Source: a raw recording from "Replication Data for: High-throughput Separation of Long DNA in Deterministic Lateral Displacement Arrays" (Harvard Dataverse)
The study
The authors drive purified, stained DNA by pressure through PDMS pillar arrays (deterministic lateral displacement) and test how DNA length, concentration and flow speed affect its sideways position. Motion is passive; there are no cells or enzymes.

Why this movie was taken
Fast flow through constrictions can break long DNA. As a check, sub-fractions were collected from a device at the highest pressure and run again; companion movies show the first pass and another re-run. Here phage T4 DNA (166 kbp, about 6 µg/mL, 1x TE with Pluronic) is filmed at the array outlet at 3000 mbar, about 29 mm/s in the gaps. Sample enters along one side, next to DNA-free buffer. Grey is widefield fluorescence of YOYO-stained DNA; pillars (pitch about 18 µm, gaps 2.8 µm, row shift 1/50) are unstained. Flow runs bottom to top (inferred). 10x, 1.6 µm/pixel; 220 consecutive frames 51.7 ms apart (50 ms exposure), 24.27 to 35.60 s of a 60 s recording. Flow start is unknown. Moving DNA is motion-blurred, single molecules cannot be followed, and apparent pattern motion may be aliased. Contrast is fixed; brightness is not comparable between movies.

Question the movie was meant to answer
How is re-run DNA distributed across the array width at the outlet, and does this differ from the first pass in a way that would suggest breakage?

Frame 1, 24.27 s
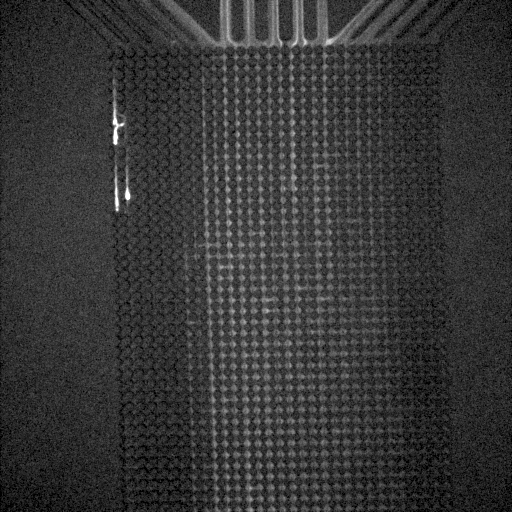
This system is a physical sorter for DNA. Stained T4 molecules, about 166 kbp each, are carried by pressure-driven flow through tilted rows of pillars. In deterministic lateral displacement, a coil that is large relative to the critical size follows the pillar tilt and is bumped sideways. Smaller or more deformable molecules follow the streamlines and stay nearer the side where they entered. By the usual empirical formula, these gaps and this row shift give a critical size near 0.6 µm, smaller than a relaxed T4 coil. Strong shear can stretch coils, however, and may break them, so fragments should appear as DNA displaced less than intact molecules.

The re-run DNA is already established across the outlet end as a broad band. Its left border is sharp and runs along the tilted pillar columns, as expected for bumped molecules, while the signal fades gradually toward the right. That faint tail could be fragments, stretched intact DNA or dispersion, and one frame cannot separate these. Most DNA leaves through the central outlet channels. Near the left wall, very bright strands with thick lower ends and tails pointing toward the outlets are probably trapped DNA aggregates, their shape supporting the inferred flow direction.

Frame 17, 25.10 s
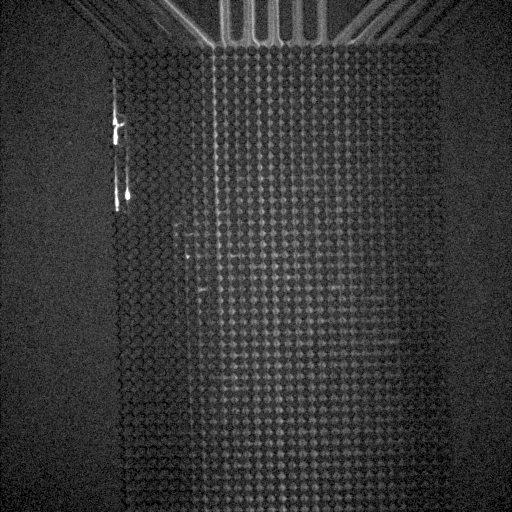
The DNA band holds its overall width and position, so sorting looks steady over this interval. The load inside it is uneven, because individual columns brighten and fade from one exposure to the next. A bright lane now runs along the tilt near the left side and continues into the leftmost loaded outlet. At this speed it is probably the blurred track of a dense DNA parcel or a small aggregate being bumped.

At the displaced edge something sticks: from about 25.0 s a compact bright speck sits in one gap while the lanes around it change. It is probably a DNA aggregate caught on a pillar.

Short transverse bright segments appear between pillars and change place, several at the left edge where faint lanes end. There DNA is probably stepping from one column to the next, the zigzag move of molecules that are not fully bumped, or lingering in slow flow between rows. A weak elastic instability of stretched DNA is another possibility, though the concentration is probably below coil overlap.

The left border is therefore less sharp than I described: sparse, changeable lanes lie outside the main band. The strands at the left wall have not moved, which supports trapping. The faint right side shows no sustained gain, so nothing new points to breakage.

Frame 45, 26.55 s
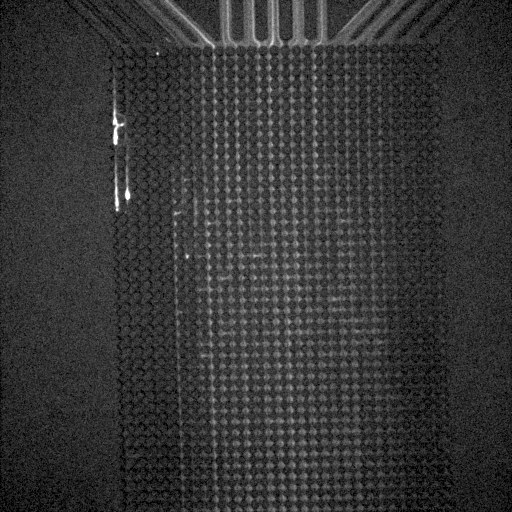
The array keeps sorting at a steady position while its DNA supply arrives in uneven pulses. Bright lanes appear in different columns and are gone a few exposures later, but the main band and faint right side hold their extent. The bright lane of the last note has faded, so it was a passing load, probably dense DNA or small aggregates.

At the left edge, a faint lane again stops partway up the array beside a short transverse segment, close to where one ended before. A parcel caught mid-transit by the exposure could give such an end, but the repeated position also suggests local lateral crossing, perhaps around a partial obstruction.

A compact speck at this edge stays fixed throughout, and another has appeared near the left outlets and remained. Both are probably newly or previously stuck DNA aggregates or debris; the wall strands also persist. Trapping could distort local flow, but there is no sustained shift toward less displacement that would indicate breakage.

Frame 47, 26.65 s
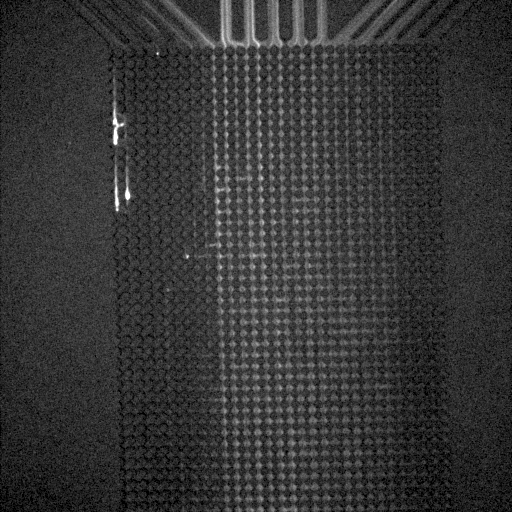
The left, most displaced border of the DNA band moves inward, toward less displacement, by about three or four columns in two exposures. The outer faint lane disappears first, then the edge gathers into a bright, sharp lane along the tilt. The leftmost strongly loaded outlet dims while the first central outlets brighten, so DNA is leaving through different channels. The faint right side moves outward by about one column at most.

Individual molecules need not have crossed those columns. DNA crosses most of this field in about one exposure, roughly 0.05 s for 0.64 mm or some 12 mm/s along its path, so each exposure shows a largely fresh batch. The edge columns hold little DNA and are filled by a few bright parcels, so the border can jump simply because the next batch contains different ones; an upstream flow fluctuation is not needed. A brief shift with a sharp edge does not indicate breakage, which should displace the distribution persistently. The "steady position" I described therefore holds only as an average.

A transverse segment vanishes and reappears in the stuck speck's row, suggesting DNA stepping between columns there or a snag. The wall strands stay fixed.

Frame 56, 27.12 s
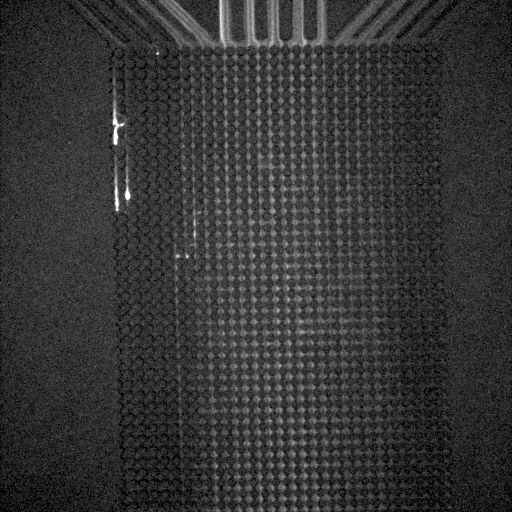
The DNA band's displaced edge is refilled, so the inward shift was reversible, and it reverses within single exposures rather than by a gradual spread. A faint lane already runs well outside the band at 26.70 s, one exposure after the sharp edge, and outer lanes then come and go to 27.12 s, when the left oblique outlets again carry several faint strands. The right side hardly changes. Fragments would not regain displacement this way. Uneven arrival of sparse DNA in the outer columns is enough to explain it.

At the outer edge, a faint lane repeatedly reaches the stuck speck's row and stops there. In the last exposure it arrives one column outside the speck, a bright spot appears beside the speck, and a brighter lane begins just downstream, about two columns toward the main band. DNA is probably stepping inward here, around a partly blocked gap or by the array's own zigzag crossing, or snagging briefly before release. The repeated location weakens my mid-transit-parcel explanation here. Such local crossing would reduce displacement without breaking DNA, though elastic effects could contribute. The wall strands remain trapped.

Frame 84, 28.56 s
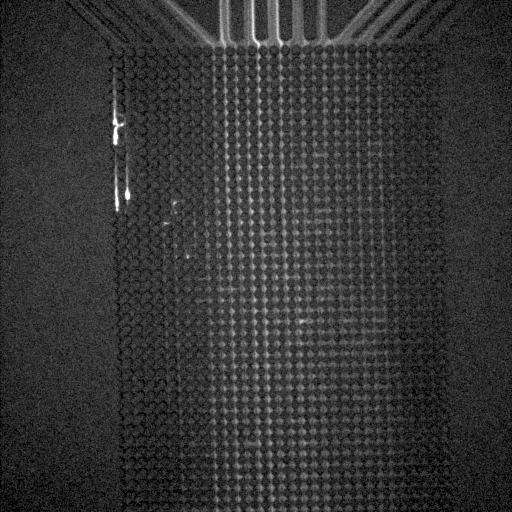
The DNA stream's displaced edge keeps shifting outward and back, so it is fluctuating repeatedly rather than settling. Around 27.8 to 28.3 s DNA again fills the outer columns and left oblique outlets. By 28.56 s the downstream outer columns have dimmed, and several bright lanes feed the first central outlets. The less displaced side shows no sustained gain, so this again fits uneven DNA supply better than breakage.

The speck near the left outlets persists until 28.2 s, then disappears within one exposure. It had been held for about 2.7 s and was probably released downstream, so its attachment was reversible. The edge speck and wall strands remain trapped.

DNA around the edge speck takes changing paths: bright spots and short transverse segments appear upstream and downstream of it. At 28.15 s the segments form a staircase leading inward from the speck, as expected if DNA steps toward less displacement here. In the last exposure, two faint lanes end three to five rows beyond it, one at a hooked spot probably bending around a pillar. A single blocked gap therefore explains too little; transient snagging, zigzag crossing or parcels caught in transit remain possible.

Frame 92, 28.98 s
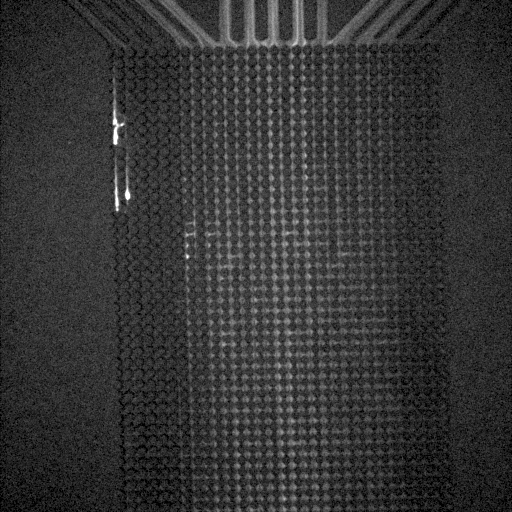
The DNA stream swings outward again within about 0.4 s, with reversals on the way, so its displaced edge is still fluctuating. By 28.98 s, DNA refills outer columns that were dim and loads the left oblique outlets, while the intense lanes feeding the first central outlets give way to a more even spread, brightest farther in. The less displaced side keeps its extent. This redistribution again fits changing flow or supply better than breakage, which would not restore displacement.

Around the edge speck, the hooked spot has gone, so any snagging there was brief. In the last exposure, a lane reaches the speck, and two bright transverse segments two to three rows downstream bridge to the next column toward the band, where the lane continues. DNA probably crosses sideways there. Similar short segments in the same rows, a few columns inward, and others inside the band mean the speck cannot be the only cause; local flow disturbance or weak elastic effects remain possible. The speck and wall strands remain trapped.

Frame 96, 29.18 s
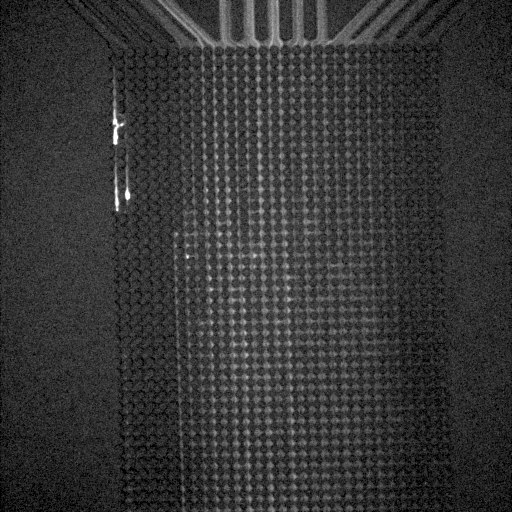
The DNA stream's edge changes again within about 0.2 s. Upstream, its displaced edge withdraws inward by roughly three columns by 29.08 s, then returns, so that by 29.18 s a single lane again runs outside the band. The less displaced side barely changes, which still favours uneven supply over breakage.

That outer lane passes one column outside the edge speck and ends at a bright spot two rows downstream. From there a faint transverse streak reaches several columns toward the band, and the strongest lanes beyond begin about three columns inward. Two readings fit: DNA is crossing sideways here, or the lane is a parcel still arriving, since DNA needs about one exposure to cross the field and the downstream part would not yet be filled. One exposure cannot separate them, and either leaves the left oblique outlets with less than the upstream edge would predict. The bridges seen at 28.98 s had already gone, so each crossing is brief. The speck may disturb the local flow, but bright bridges elsewhere mean it cannot be the only cause. Inward crossing would lower displacement in intact molecules and could mimic fragmentation. The speck and wall strands stay trapped.

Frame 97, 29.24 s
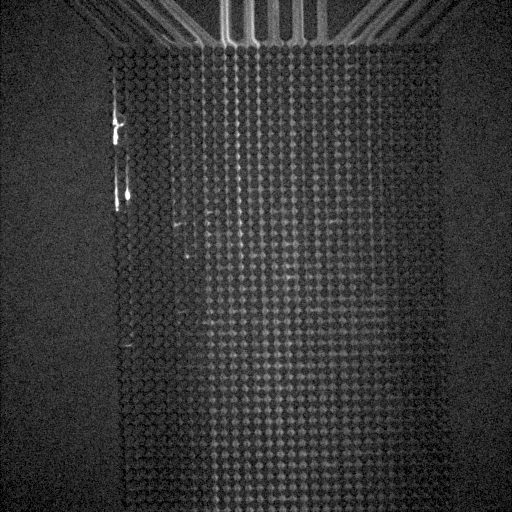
The changes of the displaced edge are being carried downstream with the DNA. At 29.18 s the outer lane filled its tilted column from upstream only as far as a bright spot near the edge speck. One exposure later that stretch is empty, and a faint lane starts at a short hooked segment about a row from the spot and continues in the same column toward the outlets. The faint columns beside it and a bright lane inside the band make a similar shift, as expected if DNA crosses most of the field in about one exposure.

The lane's end was therefore probably a parcel caught in transit, perhaps slowing briefly there. This makes inward crossing at 29.18 s unlikely for this lane. The repeated stopping place remains unexplained.

Upstream, the band edge has moved inward about three columns, while the less displaced side keeps its extent. That fits changing supply, with no evidence of breakage.

Far outside the band, a faint hooked lane appears for this one exposure close to the left wall, so a little DNA travels almost fully displaced. The speck and wall strands stay trapped.

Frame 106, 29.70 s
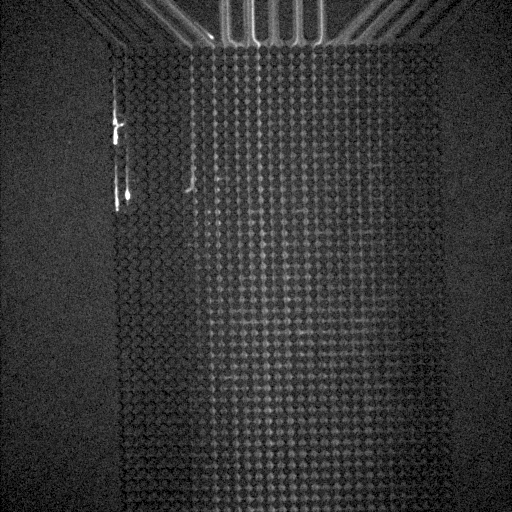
The edge speck lets go in this interval, so it was a snagged DNA aggregate, or debris carrying DNA, held reversibly for about 4.4 s. It still holds its place at 29.44 s, when a streak runs from that exact spot about five rows downstream, and at 29.49 s it is gone. In that exposure a lane begins at the streak's far end, about one column inward, and runs to the outlets.

A second parcel then shows a stop and start in the same column. At 29.60 s it is a bright spot one row downstream of the speck's old place, at 29.65 s a short streak about five rows closer to the outlets, brightest at its downstream end. One exposure later a lane begins there with a hook, steps about one column inward and runs to the outlets. It probably caught on a pillar, was dragged round it and released.

Both parcels leave their column at the same row and in the same direction, toward less displacement. That favours a place in the array where DNA steps sideways, perhaps the zigzag crossing of a tilted array, over a chance snag. Either can cost displacement without breakage.

Another bright spot lodges at a left oblique outlet mouth from 29.39 s, before the speck's release, so it is separate material. The outermost lanes have faded, while the less displaced side barely changes: still no sign of fragments. The wall strands stay trapped.

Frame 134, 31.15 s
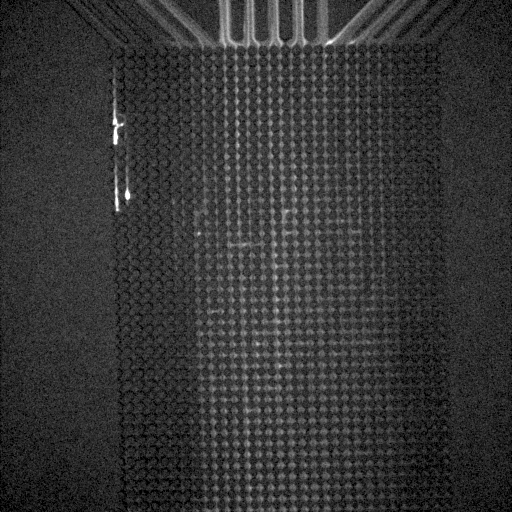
A new snag site has formed inside the DNA band. From about 29.85 s, a short bright streak about one row long stays beside the same pillars near the band's centre, while the lanes around it brighten and fade. Its brightness hardly changes up to 31.15 s, so it is held DNA rather than a run of passing parcels, and nothing is yet being stripped from it. Transverse segments flicker around it, forming a staircase across several columns at 30.89 s, but these last single exposures and also appear far from the snag. They are probably DNA stepping between columns, so the snag need not divert it. Either process would alter displacement without cutting DNA.

The displaced edge again changes: a faint outer lane stands apart at 30.69 s, ending in a hook partway up the array, and is gone by 30.89 s. The bright spot at the left outlet mouth was only briefly lodged: it slides along the oblique channel from about 29.9 s, and by 30.17 s it is gone. The less displaced side keeps its extent, giving no new sign of breakage. The wall strands stay trapped.

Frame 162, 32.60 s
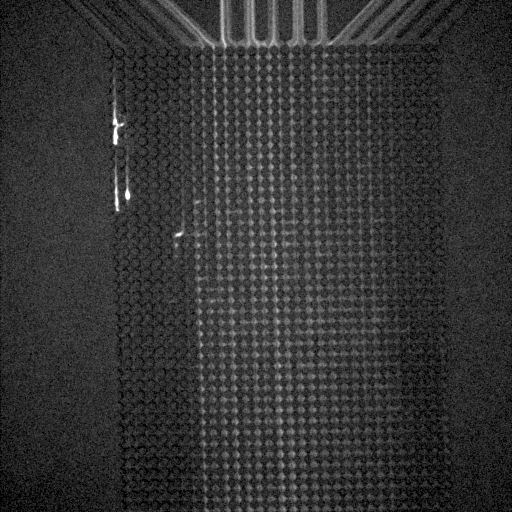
The snag inside the band lets go. It dims at 31.25 s and is gone by 31.36 s, so that DNA was held for about 1.4 s and the array recovered without lasting diversion.

Compact bright bodies then appear one after another near the displaced edge. One sits outside the band at 32.28 s, another just inside the edge at 32.34 s, a third outside at 32.44 s, and by 32.60 s one lies about two columns outside the band, drawn out toward the outlets by a faint thread. Each is seen in a single exposure only, so they are passing parcels or small aggregates that pause for well under a tenth of a second, perhaps draped over a pillar, rather than lasting snags.

They share a shape: DNA arrives in one column, brightens between pillars, and leaves one column inward. The stops recur in nearly the same rows but different columns, which argues against one blocked gap. A step toward less displacement at a set place in the array, as in zigzag motion, fits better, although slowing or elastic effects could add to it.

The edge still wanders by one to three columns and ends as a sharp lane. The less displaced side shows no sustained gain, hence no new sign of breakage. The wall strands stay trapped.

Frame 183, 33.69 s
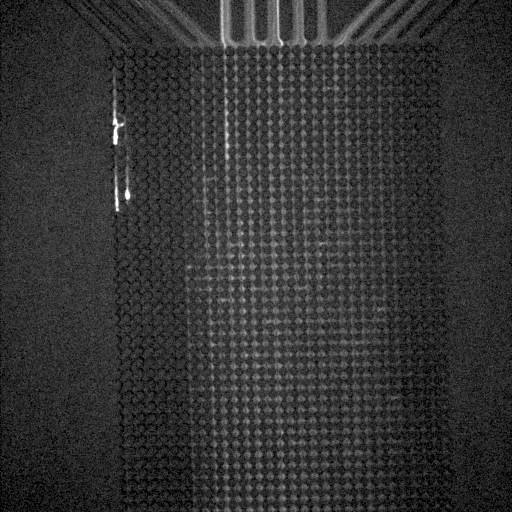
The body caught outside the band at 32.60 s is gone one exposure later, and at 32.65 s a compact bright body sits at the mouth of a left oblique outlet nearly in line with its column, so this is probably the same aggregate after a free run at flow speed. It rests there for about two exposures, then creeps outward along the channel and speeds up, leaving view by about 33.25 s. It needs about half a second for roughly 0.1 mm, far slower than the estimated gap flow, so it probably drags along the channel wall before coming free.

A DNA strand hooks inside the band near the end. At 33.58 s a bright bar bridges two columns well downstream of mid-array; at 33.63 s it is a hook with one arm drawn toward the outlets; at 33.69 s it has become a bright streak in that arm's column, leading to the first central outlet. This looks like a strand draped over a pillar for about 0.1 s and then pulled free, by flow strong enough to stretch it.

The displaced edge still wanders: faint outer lanes appear at 33.32 s and again upstream at 33.69 s, where one ends mid-array. Short transverse segments come and go. The less displaced side keeps its extent, giving no sign of accumulating fragments. The wall strands stay trapped.

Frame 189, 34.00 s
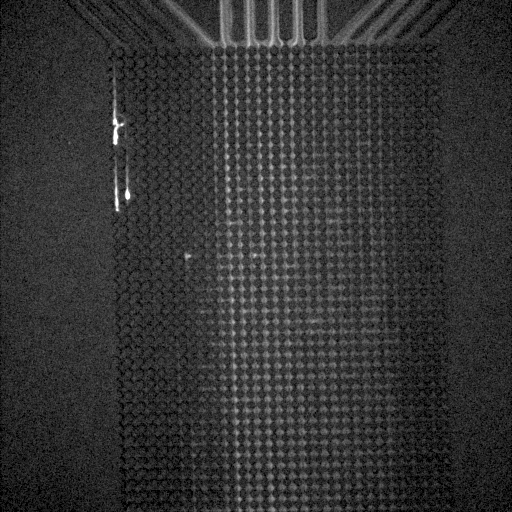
The DNA stream again spreads outward briefly, then withdraws. By 33.84 s, DNA loads outer columns near the outlets and a bright strand enters a left oblique channel. Upstream columns are already dimming, so the change travels with the flow. By 34.00 s, the downstream edge is a single bordering lane, with the densest columns just inside it feeding the central outlets. DNA supply probably varies from batch to batch; the less displaced side keeps its extent, so fragments are not visibly accumulating.

Brief stops recur around mid-array. A bright spot at 33.74 s lies in the row where the outer lane ended at 33.69 s, about three columns inward, and is gone one exposure later. Other spots appear at 33.89 s. At 34.00 s, a compact body rests outside the band, one row beyond that earlier lane's end, while a weaker spot lies inside the band in the same row. The body sits within a few micrometres of the edge speck that let go at about 29.4 s, so the same pillar has probably caught DNA twice, perhaps because of a local defect. The scattered brief stops elsewhere fit DNA stepping between columns in this band of rows, or slowing there. The wall strands stay trapped.

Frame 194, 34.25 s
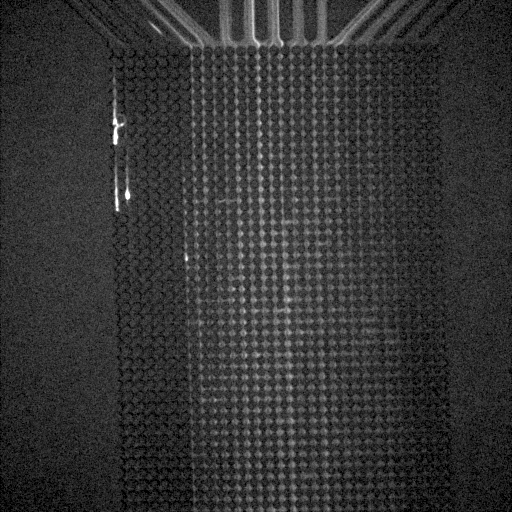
DNA holds on a pillar at the displaced edge. The compact body resting outside the band at 34.00 s stays in the same place through all five following exposures. It soon changes from a squat spot into a streak drawn out along the flow, so it is probably an aggregate anchored on a pillar and pulled by drag. A camera-timing effect cannot explain this stop, though the weaker spot in its row vanished within one exposure.

The stream swings out, partly back and out again, and by 34.25 s its edge is a sharp lane running along the tilt through the snag. That lane fades several rows downstream, while the outermost strong lane reaching the outlets lies about one column inward. Local crossing around the snag is possible, but so is a parcel caught in transit.

From 34.10 s another compact body creeps along a left oblique outlet, probably a dragging aggregate. The less displaced side shows no sustained gain, hence no new sign of breakage. The wall strands stay trapped.

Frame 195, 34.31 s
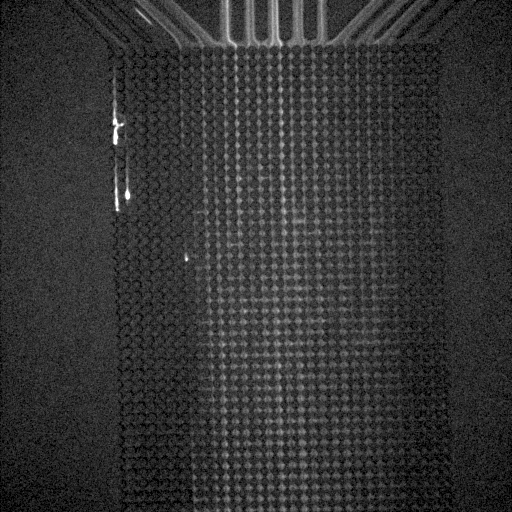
The outermost DNA lane clears past the snag and reaches the outlets, which shows the stream's edge changing as DNA is carried through. At 34.25 s this lane faded several rows beyond the snag. One exposure later a faint lane occupies the continuation of the same column down to a left oblique outlet, while the stretch around the snag is nearly empty. The lane's end was therefore probably a parcel in transit, and local crossing around the snag, which I left open, now looks unlikely for it.

The mid-array edge now lies one to two columns inward, yet a faint lane again enters the outer column upstream, so another outward swing may be arriving. The first central outlet gains DNA and the second loses it, consistent with uneven supply.

The snagged body stays bright with little DNA passing it, confirming that it is held material. The body in the oblique outlet creeps roughly 25 µm farther. The less displaced side keeps its extent, giving no sign of breakage, and the wall strands stay trapped.

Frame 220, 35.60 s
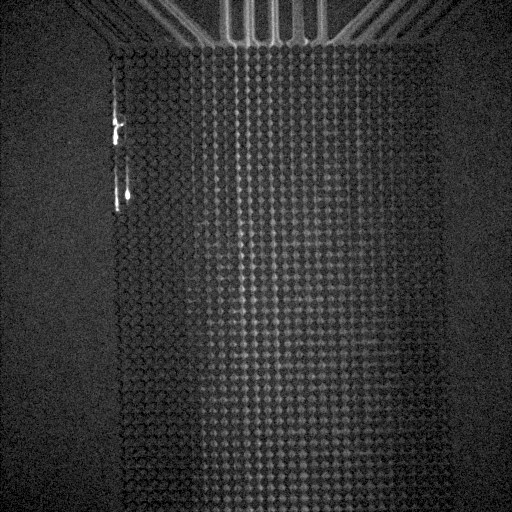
The snag at the displaced edge comes apart in this interval. By 34.40 s the held body has dimmed to a faint streak at the same site, a weak streak remains there at 34.72 s as a faint outer lane passes, and by 34.93 s the site is empty. Most of the aggregate was probably stripped away before the last of it left.

A larger, brighter strand catches about three rows downstream. At 34.82 s it arrives as a bright head at the end of a lane from upstream, at 34.87 s the head turns sideways, and at 34.93 s it is hooked, with its tail pulled toward the outlets one column inward. It is gone by 34.98 s. This is probably newly arrived DNA bent around a pillar for about 0.15 s and then drawn off toward less displacement. Another compact body pauses near the edge at 35.13 s, and a bright streak in a left oblique outlet one exposure later is more likely that material.

The displaced edge keeps wandering, and by 35.60 s dense lanes inside the band feed the first central outlets. The less displaced side keeps its extent, so this outlet record shows snagging and uneven supply, but no growing fragment population. Fragments already present could still lie in the faint tail; only comparison with the first pass could test that. The wall strands stay trapped.

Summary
Pressure-driven flow carries stained T4 DNA through tilted pillar rows. Coils that behave as larger than the critical size are bumped left; smaller or more deformed molecules should be displaced less. Sorting was already established at 24.27 s, and the broad band kept its average position to 35.60 s, sending most DNA into the central outlets, with a faint tail toward the less displaced side.

DNA crosses most of the field in about one exposure (roughly 12 mm/s along its path), mostly keeping its column. Its displaced edge changed by one to four columns from exposure to exposure with almost no memory, as expected if sparse, bright parcels arrive unevenly. These changes travelled downstream.

In a band of rows around mid-array, some DNA stepped one column inward, toward less displacement, often pausing as a short transverse or hooked segment. This resembles the zigzag step of incompletely bumped molecules.

Some material stuck and let go: the edge speck from about 25.0 to 29.44 s, an outlet speck from 25.5 to 28.2 s, a snag inside the band from 29.85 to about 31.3 s, and a body at the edge speck's old site from 34.00 s, dim by 34.40 s and gone by 34.93 s. Strands at the left wall stayed trapped throughout.

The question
This movie answers partly. Re-run DNA is spread broadly: about two thirds of the signal lies in the middle third of the width, a fifth in the least displaced third, and under 1% in the most displaced sixth, apart from the wall strands (24.27, 27.12, 33.69 and 35.60 s). No separate, less displaced population is visible.

It does differ from the first pass. There, about 30 to 40% of the signal runs in three steady columns within the most displaced sixth, and the rest is spread weakly across the width. The other re-run is concentrated at the least displaced side, with about half its signal in the last sixth. The two re-runs therefore kept different positions, as expected if the sub-fractions differ in something lasting, such as size.

Less displacement than the main first-pass lanes is what breakage would give, but it is not proof. Which sub-fraction was re-run is not stated, the concentration was about half, and deformed intact DNA would behave alike. The stable right tail says little, because fragments made in the first pass would also give a constant profile. Direct DNA sizing of each sub-fraction is needed.

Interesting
1. DNA aggregates appear to be sorted and trapped. The brightest strands sit at the far displaced wall, and at 29.24 s a faint hooked lane runs near that wall, outside the main band. Bright spots sit at the same wall in the other re-run. Large, fully bumped aggregates are likely (moderate confidence). Test by imaging at higher magnification, and with nuclease or a different surface coating.

2. Snagging is reversible and can recur at one place. Bodies hold for 0.1 to over 4 s, some are hooked and drawn out by flow (33.63, 34.93 s), then leave; one pillar probably caught DNA twice. Hooked DNA could lose displacement or be stretched toward breakage without a smaller starting size (snagging fairly sure, consequences speculative). Test by measuring hold times against pressure and DNA length, then sizing the DNA by pulsed-field electrophoresis.

3. DNA steps inward in a band of rows. Lanes tend to enter the transverse segments from the more displaced column and leave one column inward. Similar bands lie at other heights in the companion movies, which argues against camera timing. Zigzag crossing is likely; weak elastic effects are possible, since DNA well above overlap concentration makes waves in pillar arrays [PMC10603618, PMC10893274], but this sample is probably more dilute (moderate confidence). Test by varying concentration and pressure, with strobed illumination.

